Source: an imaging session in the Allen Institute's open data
# Deep visual cortex registers the changes that a mouse ignores

This mouse had learned to lick whenever one photograph replaced another, but she applied the rule mainly in one direction. Judged by her choices, her eight pictures fell into two sets of four. When the screen went from the second set to the first, she licked on 56 of 59 occasions. When the same pictures came in the reverse order, she licked on 2 of 59.

The excitatory neurons deep in her primary visual cortex were far less one-sided. They identified the new picture on nearly every missed change. They also marked its arrival with a modest surge of extra firing, about half as large in the direction she ignored. Running altered their responses more than newness did. When she stood still, one group of cells halved its response and another almost stopped. When she ran again, after she had given up the task altogether, both groups returned at full strength. This piece of cortex behaved as a source of sensory evidence whose strength depends on recent input and on locomotion. Strong evidence did not guarantee a lick.

## The circuit and the experiment

Primary visual cortex (V1) is the first cortical stage of vision. The thalamus delivers signals from the eye mainly to layer 4, and the pyramidal cells of layer 5 send the results to other cortical areas and to structures below the cortex. The 164 neurons described here lay in one plane 375 micrometres deep, probably in upper layer 5 or at its border with layer 4. They belonged to a four-month-old female from the Allen Institute's Visual Behavior project, whose excitatory cells made the calcium indicator GCaMP6f. The indicator reports bursts better than single spikes, so "firing" below means a detectable calcium rise.

The mouse was head-fixed on a running disc. A picture flashed for 250 milliseconds, followed by 500 milliseconds of grey, and repeated until it was swapped for another. A prompt lick after a swap earned water. She knew the pictures from 18 earlier sessions, but this was the first day on which occasional flashes were left out. Five minutes of grey screen came before and after the hour-long task, and a short film, shown ten times, ended the session.

She worked for 43 minutes, answering 97 of 207 changes and only 2 of 29 sham changes, though she cut short two trials in five by licking early. Then she quit, and answered none of the remaining 89 changes. Unless another study is named, every number comes from this one session.

## 1. The cortex signals changes in both directions

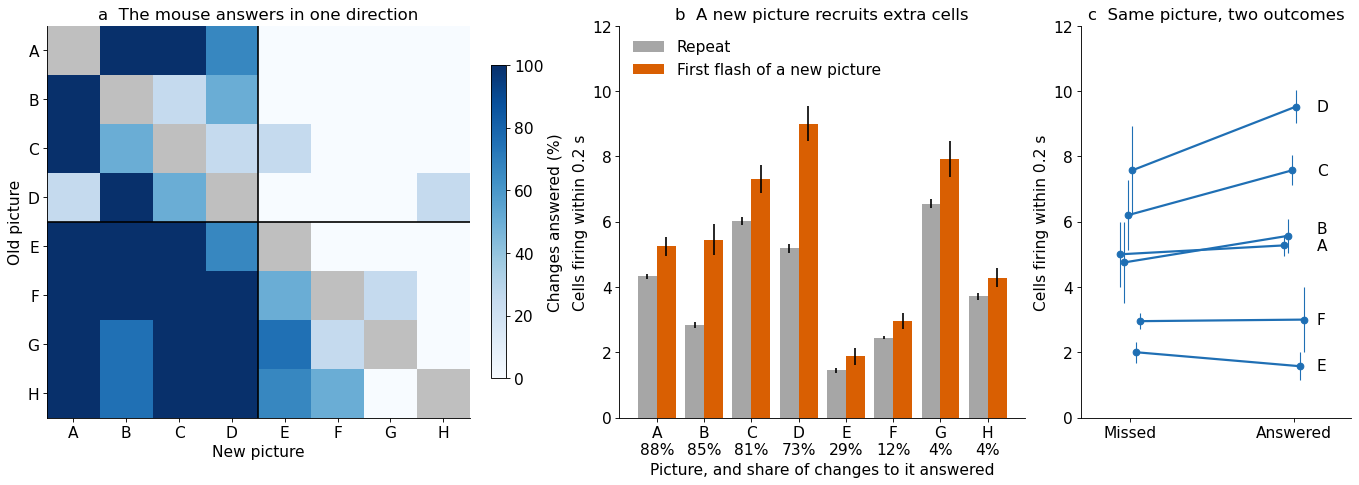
Call the pictures A to H, in order of how often the mouse answered their arrival. She behaved as though they stood on a ladder and only a step upward counted (panel a). She answered 95% of changes from E–H up to A–D, and 3% of changes back down. Changes within a set fell between: 64% among A–D and 23% among E–H. The same four pictures led in both halves of her working period. Giving each picture a rung predicted her choices on pairs left out of the fit, with a score of 0.89, where 0.5 is chance and 1 is perfect. The new picture alone scored 0.83, and a rule that ignored direction scored 0.61.

The neurons distinguished all eight pictures. Their activity in the first 0.2 seconds identified the new picture on 96 of 97 answered changes and on 109 of 110 missed ones, against a chance level of one in eight. They also signalled that the picture was new. About 4.0 cells fired that early on a repeat, and 5.6 on the first flash of a new picture. This surge ranged from about 1.2 to 1.9 times the repeat level across pictures (panel b). It was weaker in the direction she ignored: a step up to A–D added 2.1 cells, and a step down to E–H added 1.0.

Lopsided performance is known in this task. A model in which synapses weaken with use partly reproduces it, whereas a model that holds the last picture in persistent activity does not (Hu and colleagues, 2021, PLoS Computational Biology). This mouse shows a very strong form of the asymmetry. Her misses cannot be blamed on V1 failing to tell the pictures apart, although a weaker signal of newness may have contributed.

## 2. The number of cells that fire does not explain the ladder

A simple possibility is that a downstream circuit adds up V1 activity and triggers a lick above some threshold. Part of the evidence fits. Changes to A–D recruited 6.8 cells on average, and changes to E–H recruited 4.4. But for one and the same new picture, answered changes recruited only about half a cell more than missed ones, which is within chance (panel c shows the pictures with at least three trials of each kind). Average fluorescence was about a tenth higher on answered changes, allowing for running speed, pupil size, gaze and time in the session (p = 0.04). Movement may contribute even to this, because she was already braking by 0.2 seconds, ahead of a lick that typically came at 0.43 seconds.

Three observations go against a simple threshold. Picture G recruited 7.9 cells and was answered once in 27 changes, while picture A recruited 5.2 and was answered 22 times in 25. Next, the old picture mattered to the mouse but hardly to the surge. A change to A–D recruited 6.6 cells when it came from the other set and 6.9 when it came from the same set, although her success fell from 95% to 64%. Finally, the repeats that drew 92 mistaken licks recruited no more cells than other repeats, though their average fluorescence was a tenth higher.

The count in this patch is therefore not the quantity on which she decided. A broader, relative signal might be. The surrounding mesh of axons and dendrites, which pools many more neurons, responded 2.1 to 2.5 times as strongly to a first flash as to a repeat for A–E, but only 1.6 to 1.8 times for F–H. That roughly follows her ladder, though eight pictures are few to judge by. Another guess is that training gave the cells for some pictures more influence over the circuits that start a lick.

## 3. A tenth of the cells dominate the repeats, and a change calls up others

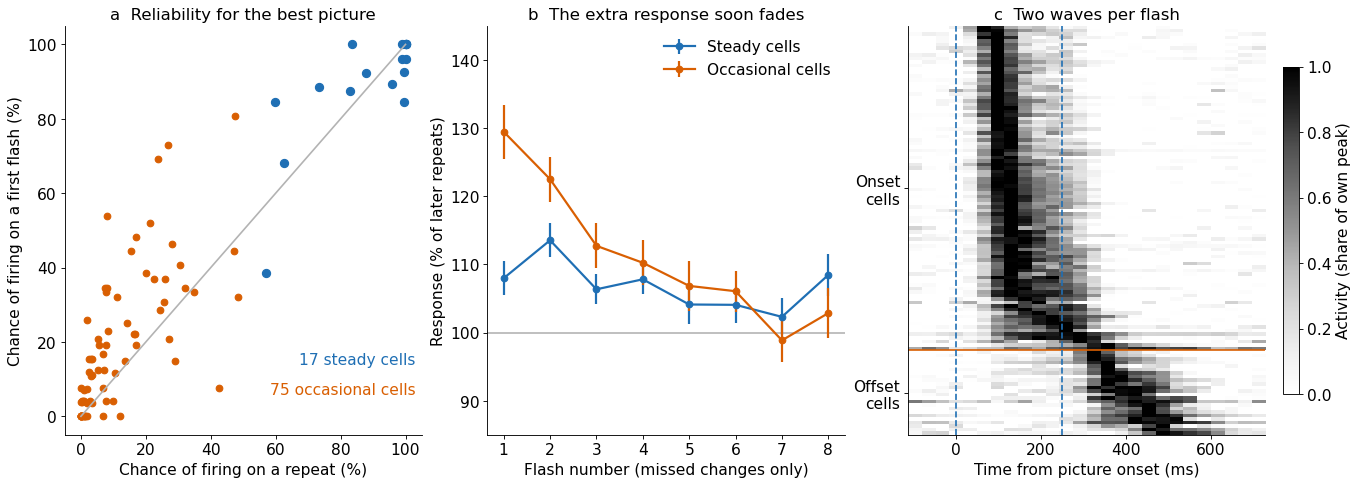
Ninety-two cells (56%) responded to the onset of at least one picture, and 54 of these responded to only one. Cells with the same favourite were scattered through the field, no closer together than other cells.

Their reliability varied enormously (panel a). Seventeen steady cells fired within 0.2 seconds on more than half of the repeats of their best picture, ten of them on more than 90%. Every picture had between one and four such cells. Together they made up a tenth of the population and produced 64% of its onset firing during repeats, or about half of its fluorescence response. The other 75 onset cells fired on an average of 11% of the repeats of their best picture, but on 19% of its first flashes. The two groups are ends of a continuum, and both carried the picture's identity. The steady cells alone identified 99% of repeats during running, and the rest of the population did nearly as well without them.

The change signal came mostly from the occasional cells. Their fluorescence rose by 6.6% on repeats of their best picture and by 9.0% on first flashes, a gain of about a third. The steady cells averaged 39% on both, once the fading glow of the previous flash is allowed for. The contrast held on trials not used to sort the cells.

The extra response lasted a few flashes (panel b). After missed changes, where no drinking intervened, the occasional cells responded 29% more on the first flash than on later repeats, 23% more on the second and 13% more on the third. The steady cells stayed within 15% of their usual level.

A likely mechanism is that a rested input pathway delivers a little extra drive, which repeated flashes use up. The extra would matter little to a cell far above its firing threshold, and a great deal to a cell just below it. In this way one population can report both which picture is present and whether it has just arrived.

## 4. A second set of cells fires when the picture disappears

Each flash set off two waves (panel c above). The onset cells reached half their peak fluorescence at a median of 109 milliseconds, with most between 84 and 176. Their order was highly repeatable: timings from separate halves of the trials correlated at 0.93.

About twenty cells fired after the picture had gone, reaching half their peak about 100 milliseconds into the grey. The slowest onset cells shaded into this second wave, but its membership was largely different. About a third of the offset cells were also onset cells, and only one or two responded to both the start and the end of the same picture. The offset cells were selective too: two-thirds followed just one picture, and half preferred picture C. Firing during the grey gap identified the preceding picture on 52% of flashes.

This could look like a memory bridging the gap, but a sensory account is simpler. The delay after the picture's end matches the onset cells' delay after its start, and the offset cells generally did not keep firing when the next flash was omitted. They probably respond to the local reversal of contrast as the picture gives way to grey, or rebound from inhibition that the picture had imposed.

## 5. Running sets the strength of both waves, especially the second

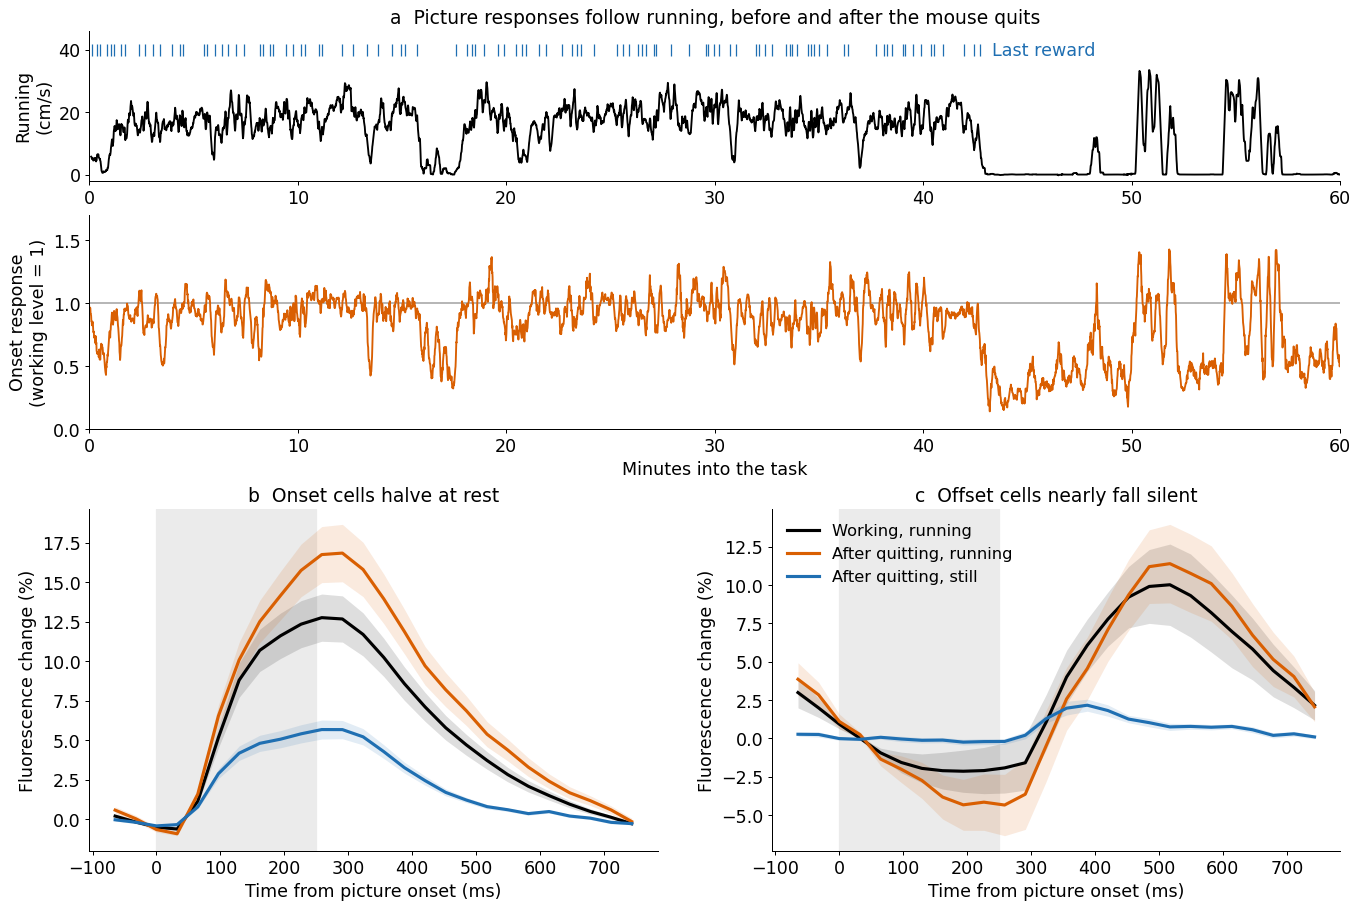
The mouse stopped running when she stopped working, and the onset response to repeats fell to 46% of its working level (panel a). That might have been taken for a loss of attention. But she later ran in several bouts, three minutes in all, without returning to the task, and the response rose to 121% of the working level. Of the 92 onset cells, 85 responded more in these bouts than during the rests around them. A pause in running much earlier in the task also brought the response down to 46%, so slow fading of the signal is not the cause.

The late bouts included 14 changes to her favoured pictures. These recruited 9.9 cells on average, against 7.6 for the same pictures when she had answered them earlier. She licked at none of them.

The offset cells depended on running far more than the onset cells did (panels b and c). At rest, the typical onset cell kept 45% of its firing and the typical offset cell kept 11%. Every offset cell lost more than half, and the group recovered in the late bouts. Running thus changed the form of the message as well as its size: the moving animal's cortex reported both the arrival and the departure of a picture, and the resting animal's cortex mainly the arrival. The pattern that identified pictures during work still identified 99% of repeats in the late bouts, but only 67% at rest. First flashes remained 94% identifiable at rest.

The effect behaved almost like a switch. Responses were at three-quarters of the working level at 1–5 centimetres per second, and rose little beyond 10. Arousal as shown by the pupil was not enough: when the mouse sat still with a pupil about as wide as during work, or wider, responses reached only 52%. Her pupil was especially wide in the late bouts, however, which may explain their overshoot. Movement of the tissue is an unlikely cause, because the cells' baseline brightness relative to their surroundings typically differed by under 1% between running and rest.

On the grey screen after the task, running left total activity unchanged, apart from one cell described below. It amplified visual input without itself driving the population. This agrees with work in the upper layers, where running boosts visual responses but leaves excitatory cells largely unaffected in darkness (Pakan and colleagues, 2016, eLife). Neuromodulators and a shifted balance of inhibition are the probable agents. Why the offset wave depends so much more on running is an open question.

## 6. The first omitted flashes evoke no alarm

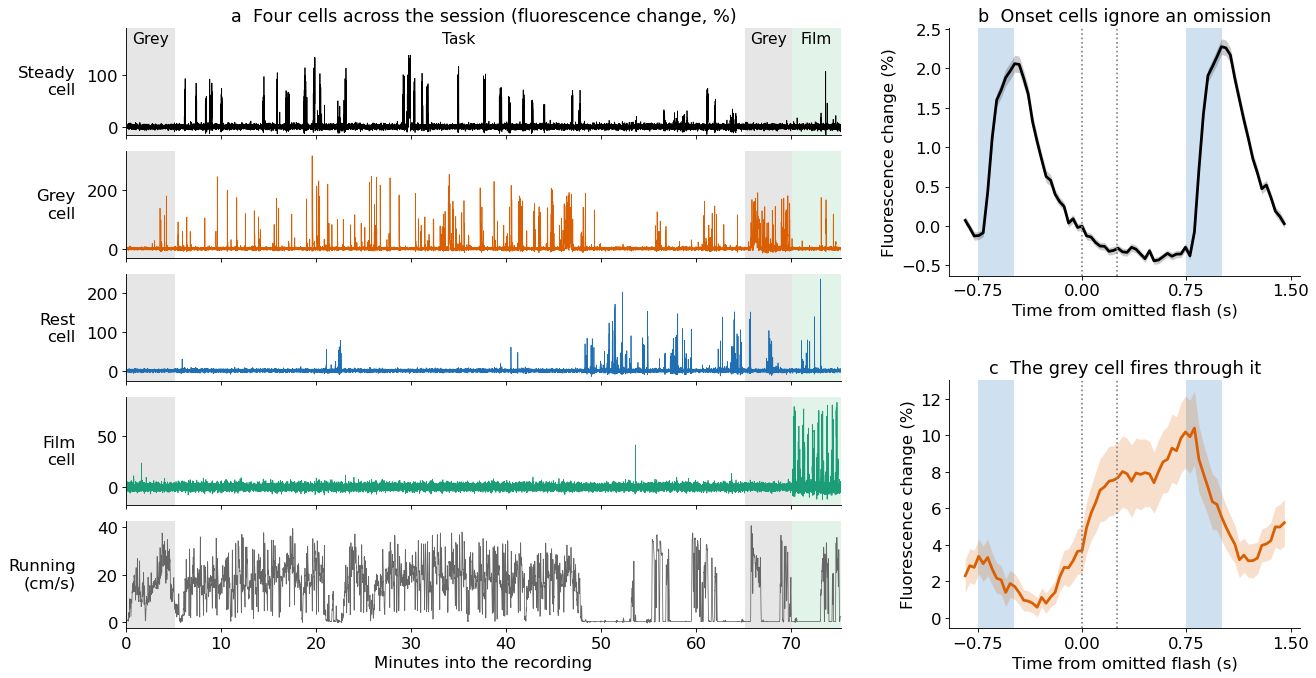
After 18 sessions of unbroken rhythm, a missing flash ought to be surprising. Yet the population stayed quiet through the 206 omissions (panel b). While the mouse worked, an average of 0.3 cells fired at the moment the picture was due. In the first ten omissions she ever saw, one cell fired once.

A small effect came on the next flash, whose fluorescence response was about 16% larger than that of the flash before the gap. The mouse also licked mistakenly at 16% of these flashes, against 5% of ordinary repeats. Both facts fit inputs that partly recover during the longer pause, making an old picture look slightly new. Hu and colleagues reported the same tendency to lick after an omission.

One striking neuron, the grey cell, did look like an omission detector (panel c). Its fluorescence climbed through the missing flash until the next picture cut it off. But it was also ten times more active late in ordinary gaps than during pictures. It was at least as active on the long grey screen after the task, when no picture was due, though much quieter on the one before. A second, faint cell behaved similarly. These cells appear to be inhibited by pictures and released by grey, which requires no prediction. Similar ramps occur in VIP inhibitory neurons in this task (Garrett and colleagues, 2020, eLife). Electrical recordings likewise find that visual cortical cells ramp straight through an omission without marking its time (Nitzan and Buzsáki, 2025, Science Advances).

## 7. Grey screens and a film bring out different cells

Activity without a stimulus bore little resemblance to the picture responses. In nearly ten minutes of grey screen, 37 cells never detectably fired, and six cells produced half of all activity. The grey cell alone produced a fifth. The steady cells, so dominant in the task, produced 4%.

Nor did the picture groups detectably reassemble on their own. The 81 most tightly correlated pairs of well-separated cells had an average correlation of 0.63 in the task. On the grey screen it was 0.02, the same as for other pairs. Cells with the same favourite picture did share slightly more of their flash-to-flash fluctuations than other cells (0.03 against 0.01). Their partnership therefore seems to come mainly from common visual input, though such sparse spontaneous firing could hide weak replay.

A few cells ran against the population. The clearest, the rest cell in panel a, was about 90 times more active when the mouse stood still than when she ran. It woke during her mid-task pause and again when she quit. At least two others leaned the same way. The state that amplifies most of this circuit evidently suppresses a few of its members, perhaps through inhibitory cells that running recruits.

The film showed that the quiet cells were not unresponsive. Of the 58 cells with no onset or offset response to the pictures, 49 responded repeatably to moments in the film. The film cell in panel a was almost silent for 70 minutes and then fired throughout the showings. In all, 155 of the 164 cells had a visual response of some kind, although cells that never fired would have gone uncounted. The film evoked about twice the average activity of the task. A cell's activity in the task said nothing about its activity in the film (rank correlation −0.04, both measured during running).

The steady cells are thus probably ordinary cells whose preferred features happen to lie in these eight photographs. Familiarity is known to reduce excitatory responses in the upper layers (Garrett and colleagues, 2020), and it may have thinned the response here. The film also differs in motion and variety, so this session cannot separate those causes.

## What the circuit appears to do

These neurons supply a sparse and accurate report of which picture is on the screen. A few cells repeat that report on almost every flash, a wider group joins in more often when the input is fresh, and another group marks the picture's end if the animal is moving. Adaptation and locomotor state could account for most of this without any expectation about the next flash. The report was available when the mouse ignored a change, and it returned at full strength when she ran after quitting. The best guess from this one animal is that her decision to quit lay in other circuits, while her one-way rule reflected both an uneven signal of newness and how those circuits used it.

